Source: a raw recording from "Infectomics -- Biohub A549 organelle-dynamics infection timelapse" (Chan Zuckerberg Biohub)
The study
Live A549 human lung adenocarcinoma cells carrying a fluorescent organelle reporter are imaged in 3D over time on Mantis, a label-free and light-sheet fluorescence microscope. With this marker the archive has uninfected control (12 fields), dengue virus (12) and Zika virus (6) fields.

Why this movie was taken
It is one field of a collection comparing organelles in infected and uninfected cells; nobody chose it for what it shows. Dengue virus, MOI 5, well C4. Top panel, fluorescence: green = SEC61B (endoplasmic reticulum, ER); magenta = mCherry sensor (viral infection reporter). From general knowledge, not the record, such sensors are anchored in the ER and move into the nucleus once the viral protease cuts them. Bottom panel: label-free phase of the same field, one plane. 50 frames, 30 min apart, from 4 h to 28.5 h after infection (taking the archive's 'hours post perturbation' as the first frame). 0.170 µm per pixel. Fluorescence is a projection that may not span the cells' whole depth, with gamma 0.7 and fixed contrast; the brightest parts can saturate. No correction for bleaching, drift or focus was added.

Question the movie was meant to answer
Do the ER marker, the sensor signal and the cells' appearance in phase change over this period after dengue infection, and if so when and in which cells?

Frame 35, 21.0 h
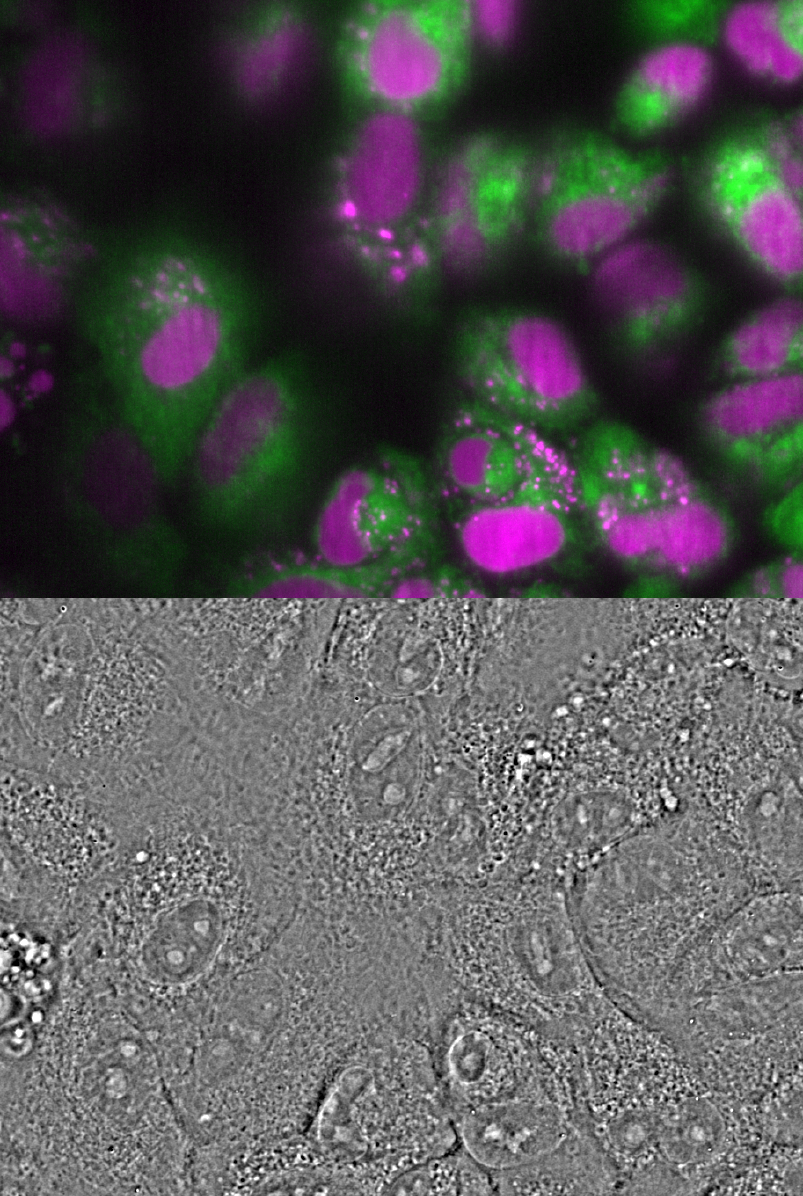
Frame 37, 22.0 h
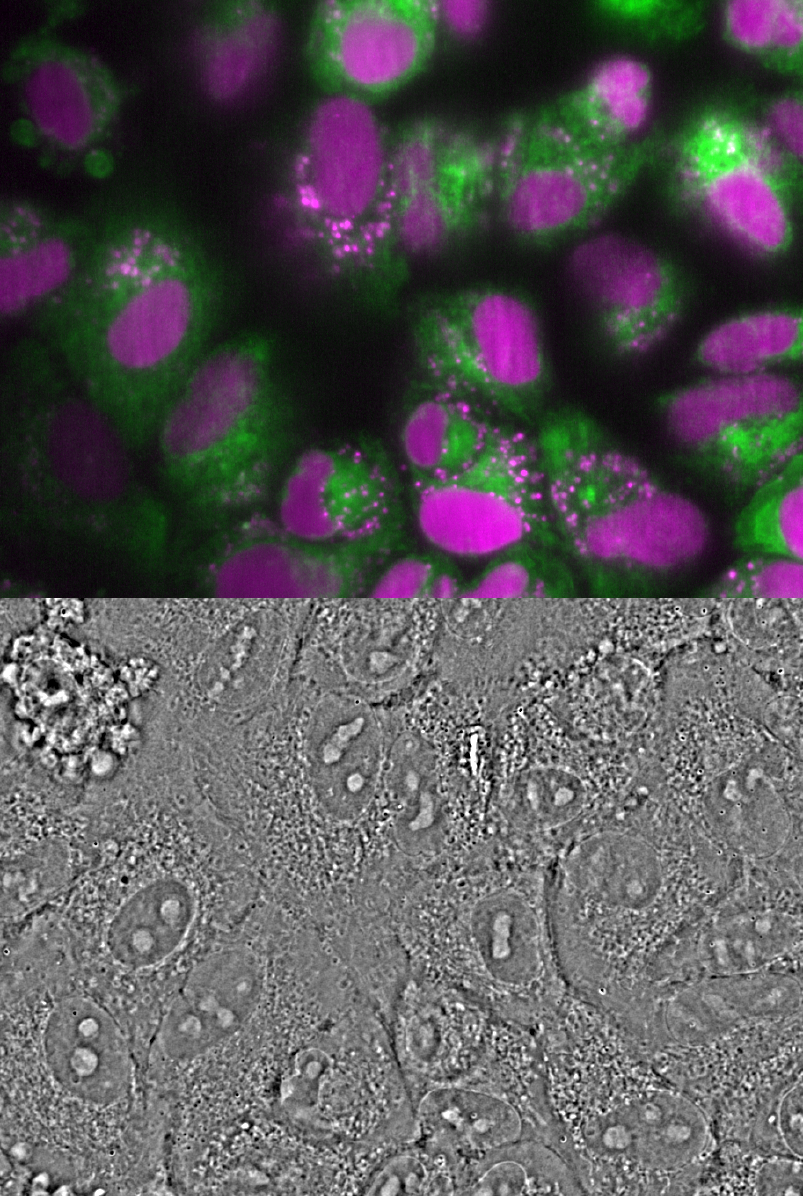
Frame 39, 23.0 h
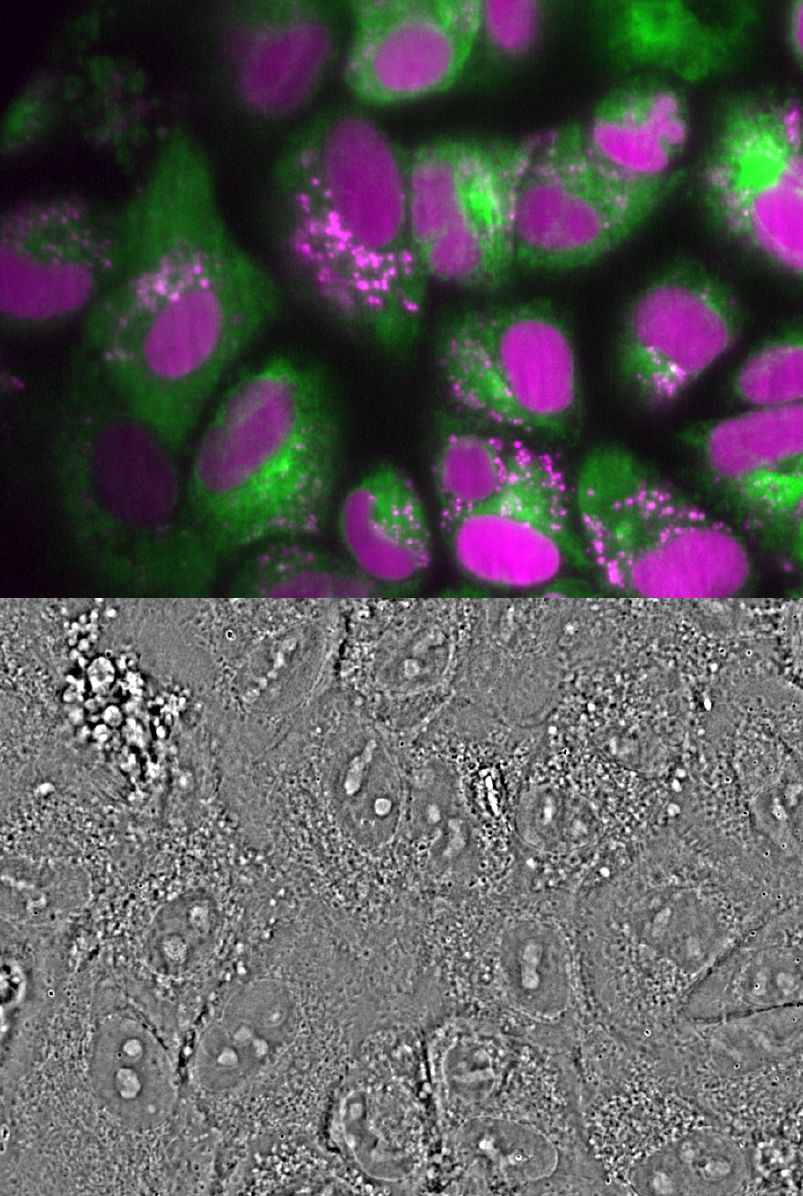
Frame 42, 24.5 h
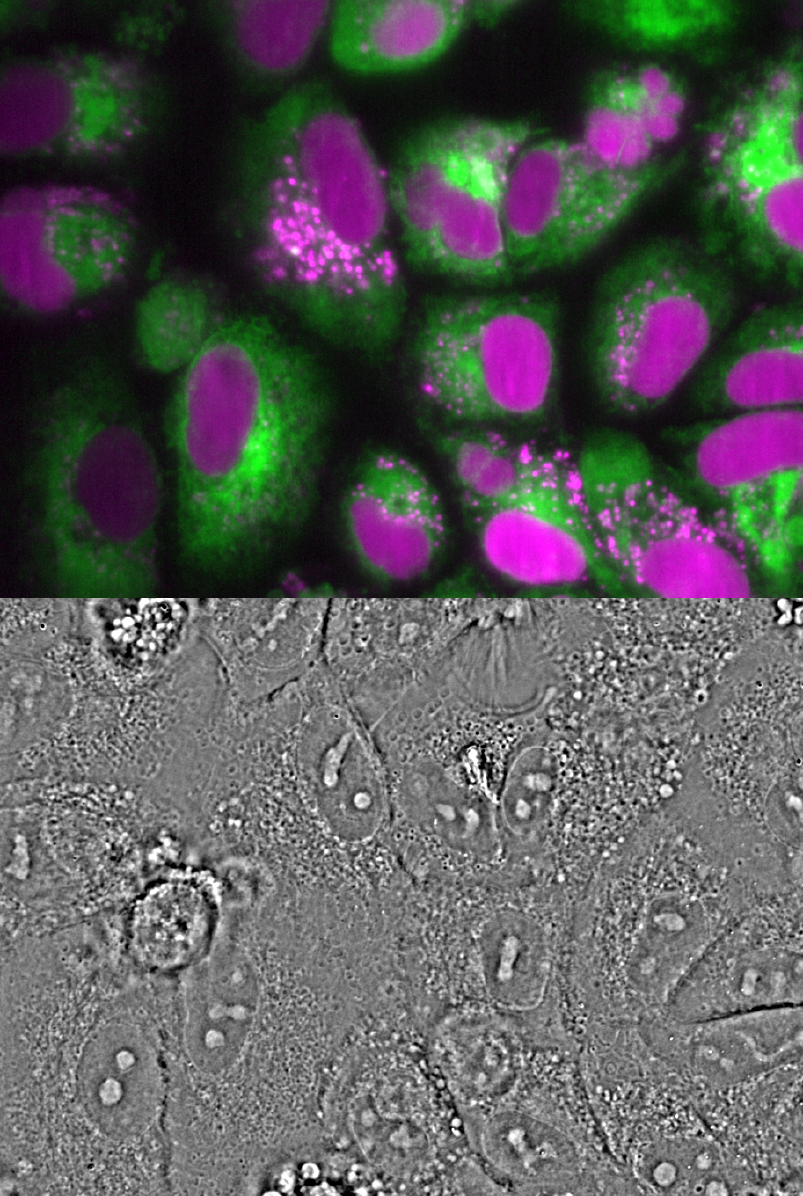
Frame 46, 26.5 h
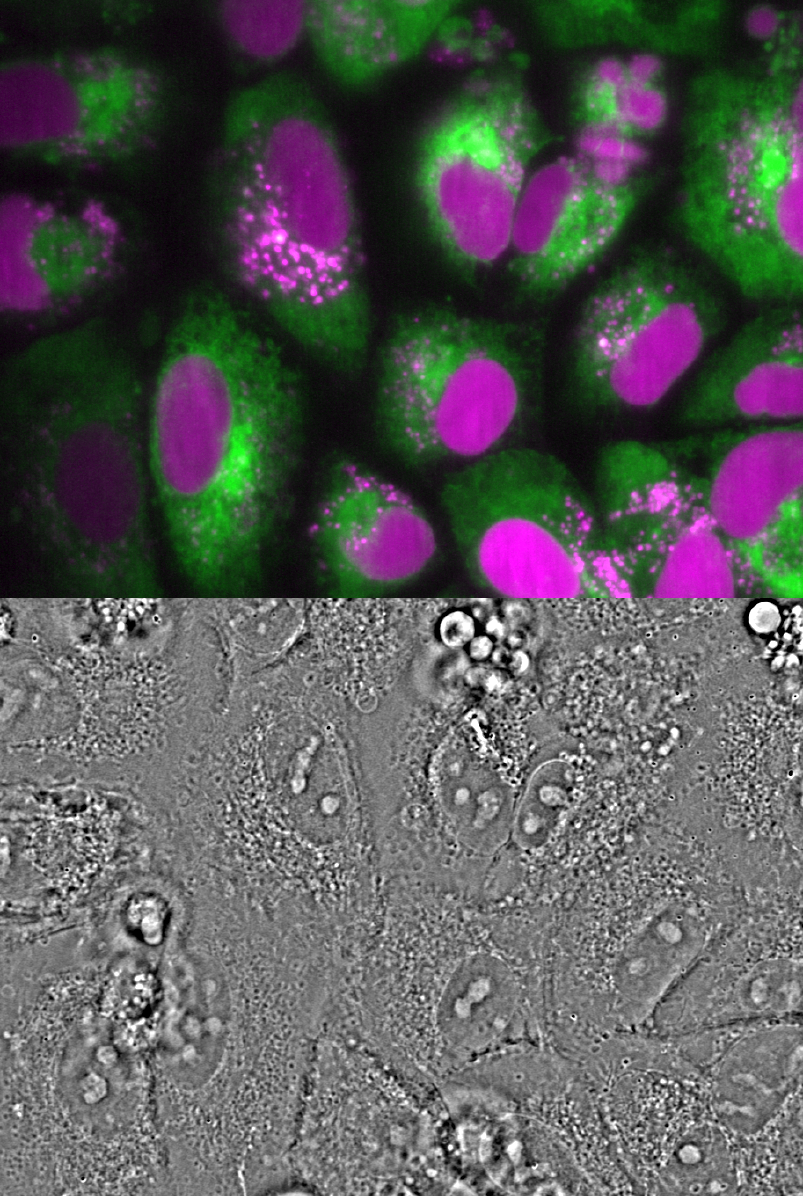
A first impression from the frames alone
Sensor-filled daughter nucleus splits into several bodies, appears to spill its mCherry, then holds it again. Seen: the nucleus is bright and single after division, constricted at 22 h, lobed around an SEC61B mass at 23 h, and several rounded bodies by 24.5 h. At 25.5 h mCherry is a diffuse halo around that mass, and at 26-26.5 h it is back in discrete bodies, which persist to 28.5 h. Several hours of retained sensor are slow compared with the blebbing deaths nearby, where nuclear signal can vanish in about half an hour. Inference: this could be micronucleation with envelope rupture and resealing, which would expose DNA to cytosolic sensors in a dengue-infected cell. Slow apoptotic fragmentation or a focus change is also possible.

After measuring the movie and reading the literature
Lobed nucleus seems to leak, then refill
In one cell of a dengue-infected culture, a many-lobed nucleus appeared to spill its red reporter through the cell in a single frame at 25.5 h and held it again half an hour later, which fits a broken and repaired nuclear envelope but was not tested with any envelope or DNA marker.

What could not be tested comes first: there is no z-stack, DNA, lamin or death marker, and uninfected cells keep their sensor out of the nucleus, so neither rupture itself nor a dengue cause can be established. The finding is one event, in one frame of one cell.

That cell is born in a division at about 19.5-20 h. Its cleaved mCherry sensor, dispersed in mitosis, is back in the daughter nucleus by 20.5 h. Over four hours the nucleus constricts, folds around an SEC61B-rich ER mass and becomes rounded lobes in two groups.

At 25.5 h the lobes almost disappear and mCherry forms a cell-sized glow. Half an hour later it is in the lobes again, staying to 28.5 h. Peak signal drops from 0.68 to 0.28 and returns to 0.55 and 0.66; signal concentration is 0.39, against 0.54-0.77 in the 16 other frames. Three of four strips outside the lobes brighten 1.6- to 2.3-fold, then dim; the fourth does not rise.

Could projection or focus have made this? In part. Frame 44 is soft, about 40% of the window signal is missing, and a large blur of frame 45 fits as well as ordinary frame pairs do. Against it, softer frames keep bright lobes, isolated neighbours lose at most 17%, and controls need 4.5-8.5 px of blur while the target needs 19.5-25.5. A depth change confined to this cell remains possible, about 20%.

The best-supported biology, about 55%, is interphase envelope rupture followed by repair and re-import. Refill takes about as long as after mitosis in the same cell. Both groups emptying together suggests one connected, lobed nucleus rather than separate micronuclei; that is inference. A second mitosis is unlikely without rounding in phase. Reversible failure of nuclear pores looks the same with this marker. Apoptosis is disfavoured by the signal's return, though the other lobed daughter I followed blebbed and died without a seen leak.

No second event was found in two other sensor movies from the same well, but sampling every 30 min and a nonspecific screen make this a weak negative. Uninfected daughters can also be lobed.

Reporter leak and refill is known from lamin-deficient and cancer cells (abstracts). The nearest papers I opened, a dengue ER reporter and nucleoporin cleavage, did not show it in the passages read. What is left as new is one apparent case in a dengue-infected culture, and a caution: one low nuclear-sensor frame need not mean death.

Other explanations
1. Projection or focus: the lobes move out of the projected slab and are seen as a blurred glow, about 20%. For: frame soft, signal missing, a large blur of frame 45 approximates it. Against: neighbours stay in place and need only 4.5-8.5 px blur, softer frames 35 and 38 keep the lobes, the ER mass stays visible, and the glow has an outline and puncta. A local depth change of this one cell is not excluded.
2. Mitosis-like envelope breakdown without division, about 10%. For: resembles frames 32-34. Against: no rounding in phase at frames 43-45, 5.5 h after the last division, two-group pattern kept; a brief event between frames could be missed.
3. Reversible loss of pore barrier or import without rupture, about 10%. For: dengue NS2B3 is reported to cleave nucleoporins. Against: cleavage should not reverse in 30 min (inference). This marker cannot separate it from rupture.
4. Early or slow apoptosis, about 5%. For: the other followed lobed daughter blebs and dies. Against: signal returns and no blebbing to 28.5 h; later death unknown.

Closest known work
Nearest opened: PMC9640912 (passages). Same: live dengue reporter whose fluorescent part enters the nucleus after protease cleavage. Differs: the passages returned, on searching for rupture, leak, lobed and fragment, describe construction and cleavage, not nuclear leak and refill. Not read whole.
PMC7354628 (opened, passages): dengue and Zika NS2B3 alter nucleoporins; altered envelope by electron microscopy; cites kidney-shaped nuclei in Zika-infected cells. Differs: Huh-7, fixed cells; no transient leak in passages read.
Not opened, abstracts only: PMC4962089 (transient spontaneous ruptures shown by a shuttling fluorescent protein in lamin-deficient cells; same signature, no infection). PMC11445188 (rupture and repair of nuclei and micronuclei). PMC8080619 (micronuclear rupture frequent and irreversible, unlike the refill here). PMC8928808 (high curvature favours rupture). PMC5180086 (Zika, abnormal mitosis in neural progenitors).
Left as new: only one apparent leak-and-refill event in one sensor-positive cell from a dengue-infected well.

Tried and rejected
Focus as the full explanation: tested by global sharpness, neighbours, peripheral strips and blur fits; disfavoured, not excluded.
Screen for a one-frame nuclear drop with recovery (418, 374 and 314 object-frames): finds the target (0.49, 0.59), but other events score equal or lower (0.17-0.38). Viewed top hits in the other two movies were blur, moved nuclei or dying cells. The lowest main-movie hit (frame 47, right edge) lies where cells die by blebbing and was not followed separately. No rate can be drawn.
Dengue-specific lobing: not supported, since uninfected daughters also show indented or lobed nuclei and ring-like SEC61B inclusions; frequencies were not counted.

